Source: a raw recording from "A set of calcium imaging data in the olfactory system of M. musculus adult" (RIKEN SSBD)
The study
In vivo two-photon GCaMP imaging of adult mouse olfactory sensory neurons (OSNs), their axon terminals in the olfactory bulb, and mitral/tufted cells, comparing activity during nasal airflow and during odors.

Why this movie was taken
It is one trial of a series on mechanosensory (airflow) responses. It shows OSN cell bodies in the olfactory epithelium of a living mouse; this site and an unnamed odor are inferred from the folder name 'OE_odor'. The GCaMP variant is not recorded. Artificial sniffing, one cycle per 0.6 s (inferred). Stimulus times are not recorded; odor onset is inferred at about 49 s from other sampled trials of the series. Both panels show the same 509 x 24 µm strip, 0.66 µm per pixel. Top: fluorescence (gray). Bottom: dF/F against the mean of 42-47 s: black no change, red +18%, yellow +48%, white +90% or more, blue -15%, cyan -30%. There are 282 frames, 0.106 s apart, each the mean of 3 scans, covering 30.0-59.8 s of a 60 s recording. No motion or bleaching correction; airflow may move the tissue.

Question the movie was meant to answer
Does fluorescence in OSN cell bodies change during artificial sniffing and during the probable odor period, and if so in which cells and when?

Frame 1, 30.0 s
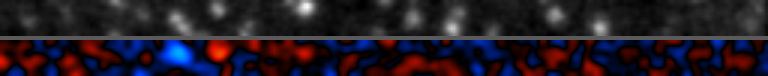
The strip shows olfactory sensory neurons in the nasal epithelium of a living mouse. Each neuron sends a dendrite with cilia into the mucus and an axon to the olfactory bulb, and typically expresses one odorant receptor, so neighbours can respond differently. In work elsewhere, odor binding acts through Golf and adenylyl cyclase III to raise cAMP and open CNG channels; calcium-activated chloride current adds depolarization, and spiking brings calcium into the soma through voltage-gated channels. Airflow pressure can also excite some of these neurons, apparently through the same cAMP cascade. GCaMP reports the somatic calcium, slowly enough that 0.6 s sniff cycles may blur together. The trial asks which cells follow airflow and which respond to the probable odor near 49 s.

Now, before that odor, roughly a dozen somata stand out above dim tissue; their brightness mixes indicator level, depth and calcium, so it does not rank activity. Most differ little from their 42–47 s reference, within patchy noise. Two neighbouring cells deviate: one sits roughly 20–25% below its reference level and the other about 20–25% above. They may be at different points in spontaneous or airflow-driven calcium fluctuations, but a small tissue shift could also do this, and one frame cannot decide.

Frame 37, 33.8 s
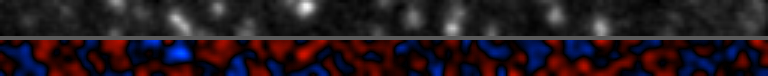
The two deviating neurons drift toward their reference level, while the epithelium around them pulses with the ventilation. The elongated one stays 20–25% below reference until about 31.7 s, climbs to roughly 10% below by 33 s and then pauses. Its neighbour sinks from 20–25% above to about 5% above. The opposite trends suggest independent changes in resting calcium, perhaps from spontaneous receptor-driven cAMP and spiking: one cell probably clearing calcium from earlier activity, the other slowly accumulating it. A pressure signal shared by both would not by itself explain opposite directions. Sideways tissue drift is too small to cause them, but a slow change in depth remains possible.

The rest of the strip holds its mean level yet brightens and dims every 0.6 s, by about 5% either way in the brightest somata and 1% in tissue. All rise together and look sharper when brighter, so the epithelium probably moves through focus with each artificial sniff. Airflow-driven calcium in the same phase could hide beneath it.

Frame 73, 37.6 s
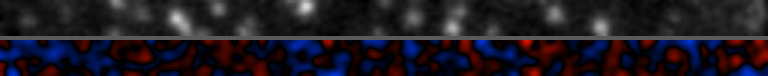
The elongated neuron that began below its reference level has now come close to it. Its deficit holds near 8–10% until about 36 s, then shrinks to 2–3% by 37.6 s. Such a stepwise, gradual climb fits a small shift in resting calcium, perhaps from slightly more spontaneous receptor-driven firing or slower calcium extrusion, better than the abrupt rise expected from a strong odor-evoked burst. A slight change in focus could still mimic it. Its neighbour remains a few percent above reference, as if still clearing a small calcium load.

The brightest neuron only swings above and below reference with the 0.6 s ventilation cycle; averaged over whole cycles it does not change, so there is no sign that its calcium falls.

The other somata hold the same mean level, with no shared rise in the population. The airflow that moves the tissue at each sniff therefore evokes no visible sustained calcium response here, and any cycle-by-cycle response stays within the movement.

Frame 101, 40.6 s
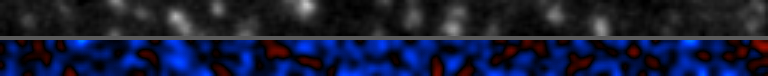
The neurons show no odor-like or cell-specific activation here. At 40.6 s many somata fall roughly 5–15% below reference together and the dim tissue between them about 4%. This is the dim half of the 0.6 s ventilation cycle, which has recurred since 30 s, but deeper than any earlier trough in this record. OSNs with different receptors would not be expected to lower their calcium in step, and a fall that includes the tissue between somata is hard to assign to them. The somata are also at their softest so far, so the epithelium probably moved unusually far from focus during this sniff; a brief dip in excitation or detection could contribute.

The elongated neuron, within a few percent of reference from 36 to 39 s, sinks again to about 10% below from 39.7 s, before this deep trough. Averaged over a whole cycle the fall persists, so it is not the ventilatory swing alone; its signal wavers, through modest calcium fluctuation or a slower change in focus.

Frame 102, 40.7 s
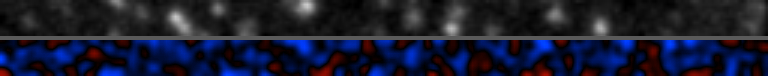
The neurons show no new activation over this single 0.1 s step; the shared dimming is only partly lifting. Most of the strip, somata and intervening tissue alike, still lies slightly below reference, but the deficits are shallower in many places. The elongated neuron recovers from about 14% below reference to 6% below, while the brightest neuron is still about 13% below. Several somata look crisper again.

A rebound this quick, with sharper cell outlines, fits the epithelium moving back toward the focal plane. It comes where the 0.6 s ventilation cycle, visible since 30 s, turns from its dim to its bright half, so artificial sniffing is the likely mover. Somatic calcium can rise quickly during a spike burst, but that would not sharpen many cells at once or lift the tissue between them. The recurring rhythm supports the movement explanation for the dip at 40.6 s better than this one step, which is close to frame-to-frame noise.

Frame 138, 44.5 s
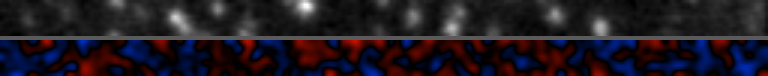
The olfactory neurons stay at rest, with no activation attributable to odor and no sustained response to airflow. The deep shared dip lifts by 40.8 s, about 0.2 s after its lowest point. The next ordinary dim phase follows near 41.2 s, and the strip then keeps pulsing every 0.6 s about its reference level. Recovery this fast, across cells and the tissue between them, fits the epithelium swinging back into focus better than many neurons restoring calcium together. The match of mean levels to reference from 42 s is partly built in, because these frames help define it.

The brightest neuron follows this rhythm, from about 10% below reference at dim phases to a few percent above at bright ones, 7% at 44.5 s; this is no separate calcium rise. The elongated neuron returns to near reference by 42 s and stays there.

The pulsing has the same timing in nearly all cells, whereas calcium signals in neurons with different receptors might be expected to lag differently. Ventilatory movement can therefore account for it, though calcium in the same phase cannot be excluded.

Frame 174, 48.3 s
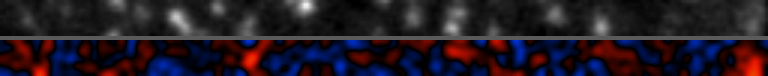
The olfactory neurons stay at rest until 48.2 s, pulsing only with the ventilation. At 48.3 s a few sites then rise together within one 0.1 s step, which could be the first somatic calcium increase of an odor response. The clearest are a dim soma between the elongated neuron and the brightest one, the fainter member of a close pair, and dim tissue at both ends of the strip, each roughly 20% above reference. The rise is scattered while the brightest and elongated neurons stay near reference, as expected if only cells with suitable receptors were recruited.

Ventilatory movement is a weak explanation: this moment lies in the dim half of the 0.6 s cycle, when most somata soften and fade, and the few sites that brighten then do so by only a few percent. Still, one sample cannot establish a response, and dim cells give noisy ratios. If odor-driven cAMP signalling and spiking have begun, these sites should keep rising; noise should fade.

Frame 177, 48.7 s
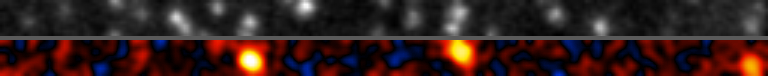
Three olfactory neurons are now clearly activated, most likely by the first odor reaching the cilia. The dim soma between the elongated and brightest neurons climbs at each step, from about 20–25% to 80–90% above reference in 0.4 s. The pair's fainter member follows to about 60%, while a soma at one end of the strip reaches about 45% early and then levels off or slips slightly. The patch at the opposite end fades, so it was probably noise.

Such a steep rise confined to whole somata fits receptor-driven cAMP depolarizing the cell and spiking bringing calcium into the soma. Tissue movement is now a poor explanation, because the pair's other member, the brightest neuron and the elongated one stay near reference. Sparse recruitment fits neurons with different receptors, and the different time courses could reflect sensitivity or odor access. A pressure change at odor delivery remains possible, since the onset slightly precedes the inferred 49 s.

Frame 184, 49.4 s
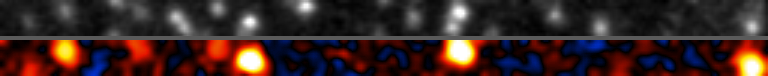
The odor response is deepening and recruiting more neurons. The three early responders keep accumulating somatic calcium: the first reaches the display ceiling of 90% above reference and its soma still brightens, the pair's responding cell joins it by about 49.2 s, and the soma at the strip's end climbs from about 40% to near the ceiling. That last cell's earlier levelling off was therefore only a brief pause or noise.

A fourth neuron, toward the opposite end, rises from about 15–20% at 48.7 s to 50–60% by 49.2 s, then slows. Its lag of roughly half a second, about one sniff, could reflect a less sensitive receptor, slower cAMP build-up or later odor arrival. Two other dim somata climb more slowly, from 10–15% to about 20–25% above reference, probably as weak responders; one is the neighbour of the elongated neuron that began the record above reference.

The brightest and elongated neurons stay near reference, so recruitment remains selective. Calcium building over about a second favours sustained receptor drive over a brief pressure pulse, though sustained airflow change is not excluded.

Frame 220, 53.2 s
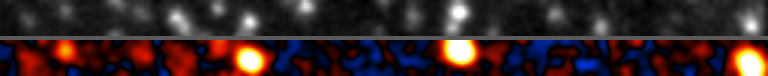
The odor response passes from recruitment through its peak, and the neurons differ in how long they hold it. The three strong responders stay at or above the 90% ceiling throughout. In raw brightness the first responder and the soma at the strip's end keep gaining until about 51–51.5 s, then lose under a tenth of their rise by 53.2 s; the pair's responding cell rises too, until it saturates the display. The fourth neuron peaks earlier, near 49.7 s, and falls from about 60% above reference to 33%. The two weak responders reach 25–30% near 51 s and ease to about 20%, and a third dim soma, beyond the fourth neuron, reaches about 15%.

Continued receptor drive probably balances calcium extrusion in the strong cells. The fourth may be adapting: in OSNs, calcium–calmodulin inhibits CNG channels (PMC7198493). A falling odor supply could also lower its signal.

The elongated neuron climbs late and slowly, to roughly 10–15% above reference by 52–53 s. Weak drive, slow resting calcium fluctuation or a change in focus could do this. The brightest neuron only pulses with ventilation. Four seconds of selective elevation argues against a single brief pressure pulse.

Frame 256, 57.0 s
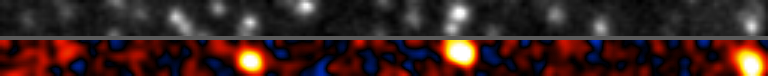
The responding neurons are now slowly losing somatic calcium, but the three strong responders remain highly elevated. The first responder shows this best: by 57.0 s its raw brightness keeps only about 60% of its peak rise, and the part of it above the 90% ceiling shrinks. The soma at the strip's end keeps about three quarters; the pair's cell dims too, but its loss is partly hidden by display saturation. The fourth neuron falls from about 33% to 20% above reference, and the weak responders sink to 5–10%.

Calcium extrusion probably now outpaces entry as receptor drive weakens, through adaptation or a falling odor supply. With no recorded odor offset and no abrupt synchronous drop, the two cannot be separated; slow indicator decay could also smooth an offset. Loss of focus is less likely, because non-responding somata and the tissue between cells hold their mean levels while they pulse with the ventilation. The elongated neuron also returns to near reference by about 57 s, so its late rise was transient. The brightest neuron keeps its mean level, with no sign of inhibition.

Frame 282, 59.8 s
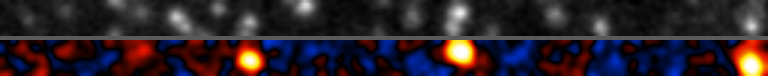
The responding neurons keep losing somatic calcium slowly, yet the record ends before the strong ones recover. All three strong cells dim at a similar pace over these three seconds, each losing about a tenth of its raw brightness. The first responder has gone furthest overall, keeping just over half of its peak rise, against nearly two thirds in the soma at the strip's end. Only its core still nears the 90% ceiling at the end. The fourth neuron falls from about 20% to 10–15% above reference, roughly a quarter of its peak. One weak responder persists at about 10–13%, a dim soma near the elongated neuron.

The softer, dimmer somata at 58.0 and 59.8 s and the crisper ones at 58.8 s are opposite phases of the 0.6 s ventilation cycle, which continues unchanged through the response. Calcium clearance probably exceeds a weakening entry, but adaptation and odor removal remain inseparable.

Over the trial, a sparse set of neurons activated from about 48.3 s, with no sustained airflow response beforehand. A sniff-locked fluctuation ran throughout, but it looks like tissue movement, so airflow-driven calcium at each sniff is neither shown nor excluded.

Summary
Each olfactory sensory neuron typically expresses one odorant receptor. Work elsewhere shows that odor binding raises cAMP, opens CNG channels and drives spiking, which brings calcium into the soma, where GCaMP reports it. From 30 to 48.2 s the population rested. One elongated neuron recovered from 20–25% below reference while a neighbour sank from 20–25% above it. Throughout the record the whole strip brightened and dimmed every 0.6 s, by about 5% either way in the brightest somata, sharpening as it brightened: probably tissue movement driven by the artificial sniffs. The shared dip at 40.6 s was an unusually deep trough of this cycle.

From 48.3 s a sparse set of neurons activated. Three reached about 90% above reference or more by 49.4 s, and a fourth, starting about half a second later, reached 50–60%. Three others peaked at about 15–30% near 51 s, the elongated neuron rose late to 10–15%, and the brightest did not respond. The strong responses peaked near 51–52 s, then weakened, probably as calcium extrusion outpaced entry. At 59.8 s they were still elevated, the first keeping about half its peak rise and the fourth about a quarter. Selective receptor drive explains this best.

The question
The movie answers this partly. For the probable odor period the answer is clear: somatic fluorescence rises in three strong responders, one intermediate and probably three weak ones, starting at 48.3–49 s and persisting in the strong cells at 59.8 s. In two other trials of the same field the same cells respond, with the strong ones again starting at 48.3–48.4 s, so the event is locked to the trial protocol. That odor caused it is inferred, because stimulus times are missing and the onset slightly precedes the expected 49 s; an airflow change at delivery is not excluded.

For artificial sniffing, there is no sustained response from 30 to 48.2 s. A sniff-period fluctuation is present, and in all three trials, but it has nearly the same timing in cells and tissue, follows sharpness and reverses weakly at a few sites, as movement through focus would. Any component out of step with it is below about 2%. Calcium in the same phase cannot be excluded, because no part of this record lacks the rhythm.

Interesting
1. The strong responders were dim at rest, whereas the brightest neuron did not respond in this or the two other trials. Low resting calcium might leave more room for a response, but depth, indicator level and receptor identity could explain it equally well. A low baseline also inflates dF/F, although their raw brightness clearly rose. Confidence is low; a ratiometric indicator and several odors would test it.

2. The neuron that began 20–25% above reference is one of the weak responders. In the two other trials it began slightly below reference, yet still responded, so its high start was not a fixed feature; it may have been recovering from earlier receptor activity. The elongated neuron's low start recurred in one of those trials. Sideways drift is too small to explain that low start, but depth changes are not excluded. Confidence is low; volumetric imaging with and without airflow would test it.

3. The fourth neuron started about half a second later, peaked near 49.7 s and declined while the strong cells were still at their peak; its lag and early decline recur in the other trials. A less sensitive receptor or faster adaptation could do this. Diverse response kinetics, stable across trials, are known among OSN somata (PMC7335155). Confidence in the difference is high, in its cause low; concentration series with timed odor offsets, then blocking CNG-channel desensitization, would help.

